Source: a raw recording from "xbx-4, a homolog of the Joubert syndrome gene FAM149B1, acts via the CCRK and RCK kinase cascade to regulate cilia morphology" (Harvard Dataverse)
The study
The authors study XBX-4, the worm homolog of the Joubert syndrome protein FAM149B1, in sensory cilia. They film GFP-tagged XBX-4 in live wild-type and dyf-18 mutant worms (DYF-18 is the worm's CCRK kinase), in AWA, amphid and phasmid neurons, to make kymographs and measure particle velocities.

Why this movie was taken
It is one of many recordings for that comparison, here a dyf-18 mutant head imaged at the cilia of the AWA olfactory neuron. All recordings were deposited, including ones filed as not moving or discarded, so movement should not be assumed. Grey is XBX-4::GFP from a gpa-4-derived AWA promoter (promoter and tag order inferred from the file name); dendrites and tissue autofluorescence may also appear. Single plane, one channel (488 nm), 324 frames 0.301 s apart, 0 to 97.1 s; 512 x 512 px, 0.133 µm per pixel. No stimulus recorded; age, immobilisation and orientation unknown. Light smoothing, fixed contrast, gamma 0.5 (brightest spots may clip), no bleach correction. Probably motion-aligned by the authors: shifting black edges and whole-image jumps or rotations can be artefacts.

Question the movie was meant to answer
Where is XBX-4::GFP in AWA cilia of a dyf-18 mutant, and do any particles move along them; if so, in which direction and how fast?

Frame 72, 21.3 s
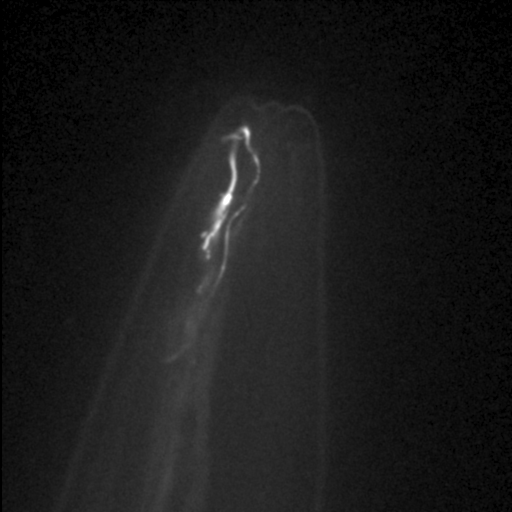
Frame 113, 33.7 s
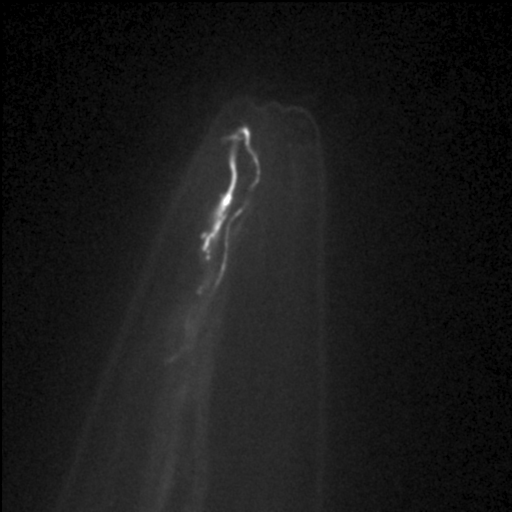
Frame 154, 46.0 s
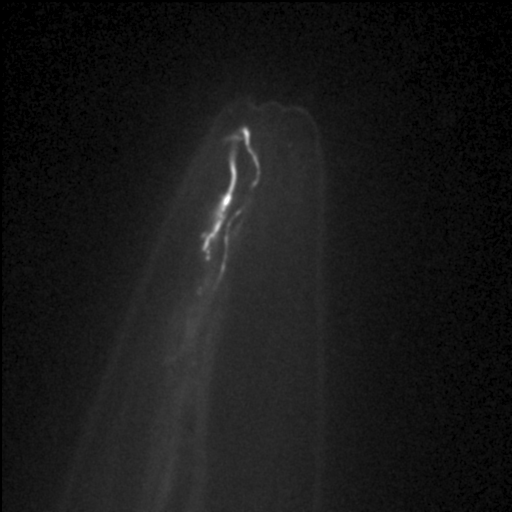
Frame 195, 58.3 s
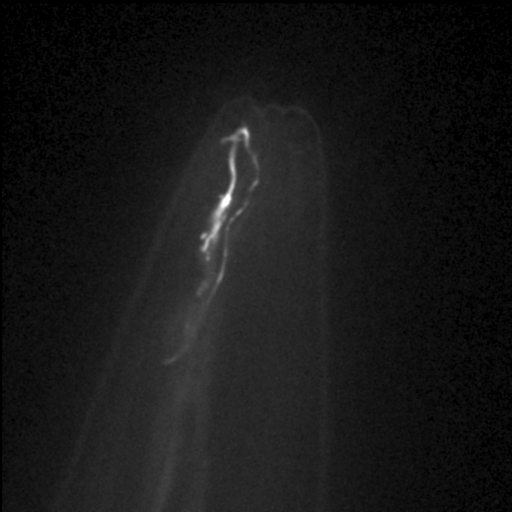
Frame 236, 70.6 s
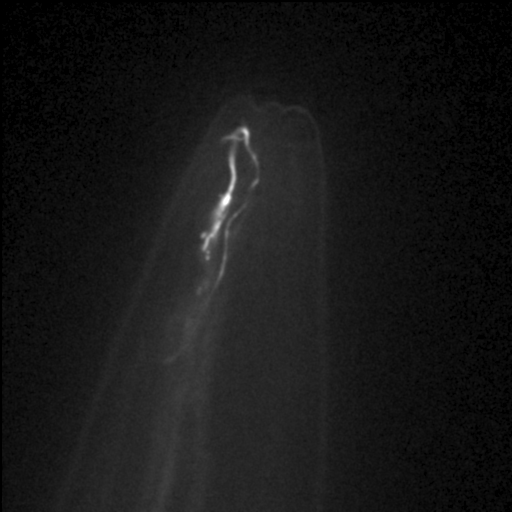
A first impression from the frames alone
Rare opposite runs at about 2.5-3 µm/s, faster than reported dynein-driven IFT. Seen: at least three faint spots cross the rear segment against the main traffic at roughly twice the 1.1-1.35 µm/s reported for retrograde IFT in other C. elegans cilia. Inference: they may be dynein trains in a specialised or mutant cilium, dynein carrying little load, or XBX-4 on a carrier other than a standard train. Depth slope would make the true speed higher still, so it cannot explain the excess. Faint spots sampled every 0.3 s could still be mislinked, which limits confidence.

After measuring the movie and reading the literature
Fast return traffic in two mutant smell-neuron cilia
In 2 of 4 movies of worms lacking the kinase DYF-18, a few spots of the cilium protein XBX-4 travel back along the smell neuron's long cilium at roughly 2.5-3 micrometres per second, about twice the outward speed there; whether the mutation causes this could not be tested.

What could not be tested comes first: no usable wild-type AWA comparison, no dynein marker, no faster film. So the runs and their speed are seen; cause and motor are not.

Cilia are built by trains that carry material out to the tip and back. In this dyf-18 mutant the AWA cilium appears to run to the nose, make a hairpin and continue back as a thin process about 25 µm long (anatomy inferred). XBX-4::GFP spots stream away from the nose at 0.55-0.65 µm/s, reaching 1.35-1.45 at the rear. This is close to published slow kinesin-II and fast OSM-3 speeds, so pixel size and frame interval must be about right.

Against this stream a minority of spots returns toward the nose much faster. Nose-ward signal has one speed peak, 2.9 µm/s. Four tracks pass a strict score where shuffled data give 0.18 on average (max 1 in 60); at a looser score fourteen pass against 4.3 (max 9), and looser still the excess fades, 20 against 13.2. Fits span 2.3-3.5 µm/s. The best are visible without directional filtering. Injected spots at 1.2 and 1.7 µm/s were always recovered, yet no such population appears. Mislinking needs a comb of spots about 0.5 µm apart, not evident in the strips. Averaging, projection and the two alignment steps cannot make such slopes (inference).

It repeats in 1 of 3 other dyf-18 movies: 023 shows 11 tracks against 2.1, at about 2.6 µm/s, though its rear profile is only 2.2-2.5. Movie 028 shows no excess and 022 has scattered speeds. One off-path control, at +12 px, gave 9 weak tracks, unexplained. Neither wild-type movie shows fast runs, but their paths are short and show little traffic even outward, so they decide nothing.

The best explanation is retrograde IFT, presumably dynein, running fast in these two animals. The excess is smaller than the first reader thought: the nearest paper opened reports about 1.7 µm/s for wild-type phasmid dynein trains, besides 1.1-1.35 in an older study. A factor of about 1.5-1.8 remains. Temperature could explain part. AWA identity, cilium length and loss of DYF-18 are all possible causes; a non-IFT carrier is not excluded.

The source paper's text was not accessible. Its record says AWA and dyf-18 velocities were quantified, so the authors may have this number. A limited search found no C. elegans retrograde IFT near 3 µm/s. I rate this a sound measurement in few animals, of moderate interest until wild-type AWA is measured.

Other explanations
For the cause of the speed (shares given that the runs are real; judgement, none tested):
1. Property of AWA or of any long cilium, about 45%. For: AWA cilia have a unique cytoskeleton. Against: nothing decisive.
2. Mutant effect through microtubules or train load, about 30%. For: loss of these kinases alters IFT and microtubule stability. Against: no wild-type comparison, and 2 of 4 mutant movies without a consistent signal.
3. Temperature or assay difference, about 25%. For: wild-type values range from 1.1-1.35 to about 1.7. Against: outward speed is 1.35-1.45, so warming explains perhaps 10-20% (inference).

For the runs themselves:
4. Mislinking, under 5%. A 1.3 µm/s spot moves 0.39 µm per frame, a 2.9 µm/s spot 0.87; mislinking needs a comb of spots about 0.5 µm apart, not evident in the strips.
5. Crossings with outward tracks or filter artefact: under 5% for the best four, 30-40% for the weakest, since shuffles also yield weak tracks.
6. Non-IFT carrier, about 10-15%, not excluded.
7. Depth tilt: projection only lowers measured speed, so cannot create the excess (inference).

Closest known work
Nearest: PMC5331336 (passages opened). XBX-1::EGFP dynein trains in wild-type C. elegans return at about 1.7 µm/s, constant along distal and proximal segments. Same: retrograde, roughly constant. Differs: 1.5-1.8 times slower than here; phasmid, wild type, dynein marker. Left as new, if not in the source paper: 2.5-3 µm/s for XBX-4 spots in AWA of two dyf-18 animals.
PMC3112216 (passages opened): retrograde 1.11-1.35; outward 0.75-0.79 then about 1.2.
PMC11593760 (passages opened): AWA IFT analysed only in the proximal stalk; no AWA retrograde speed in passages read.
PMC9391949 (passages opened): dyf-18(ok200) and AWA morphology, no IFT speed in passages read.
PMC13126320, PMC11970479 (passages opened): no relevant retrograde speed. PMC11217292: no match for 'retrograde'.
PMC8492061, PMC10200814, PMC5662288, PMC8500422: abstract openings only. Chlamydomonas retrograde IFT near 3 µm/s is recalled, not checked.

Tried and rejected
Results against or weakening the reading:
- First detector (mean score >0.05): 23 tracks on the path but 11-23 in shuffles, with shuffle median speed 2.5; rejected as too lax. With the strict score, weak shuffled tracks also had median 2.6, though spread 1.2-5.2.
- Off-path controls: 0 at -8 px, 2 at +8 px, but 9 at +12 px; the last is unexplained.
- The detector is also poor for the dense, curved outward stream: 23 vs 19.6 shuffled.
- 028 no excess; 022 inconsistent speeds; 023 front part 3 vs 1.2 (max 4), no excess.
- Injected 2.9 µm/s spots in the main movie passed 8/25.
- Front-segment retrograde speed in the main movie not claimed: brightness steps contaminate it.
Processing: single plane, so no stack projection; main frames not averaged. Kymographs average 5 px across the path and squared grey values to undo gamma 0.5 (only approximate for 022, 028 and wt71). Author alignment leaves whole-path steps at about 53.5 and 93 s, away from the four secure tracks; a step would make a vertical line, not a 3-4 s slope.
Literature: ten searches found no C. elegans retrograde IFT near 3 µm/s; the open set is incomplete.

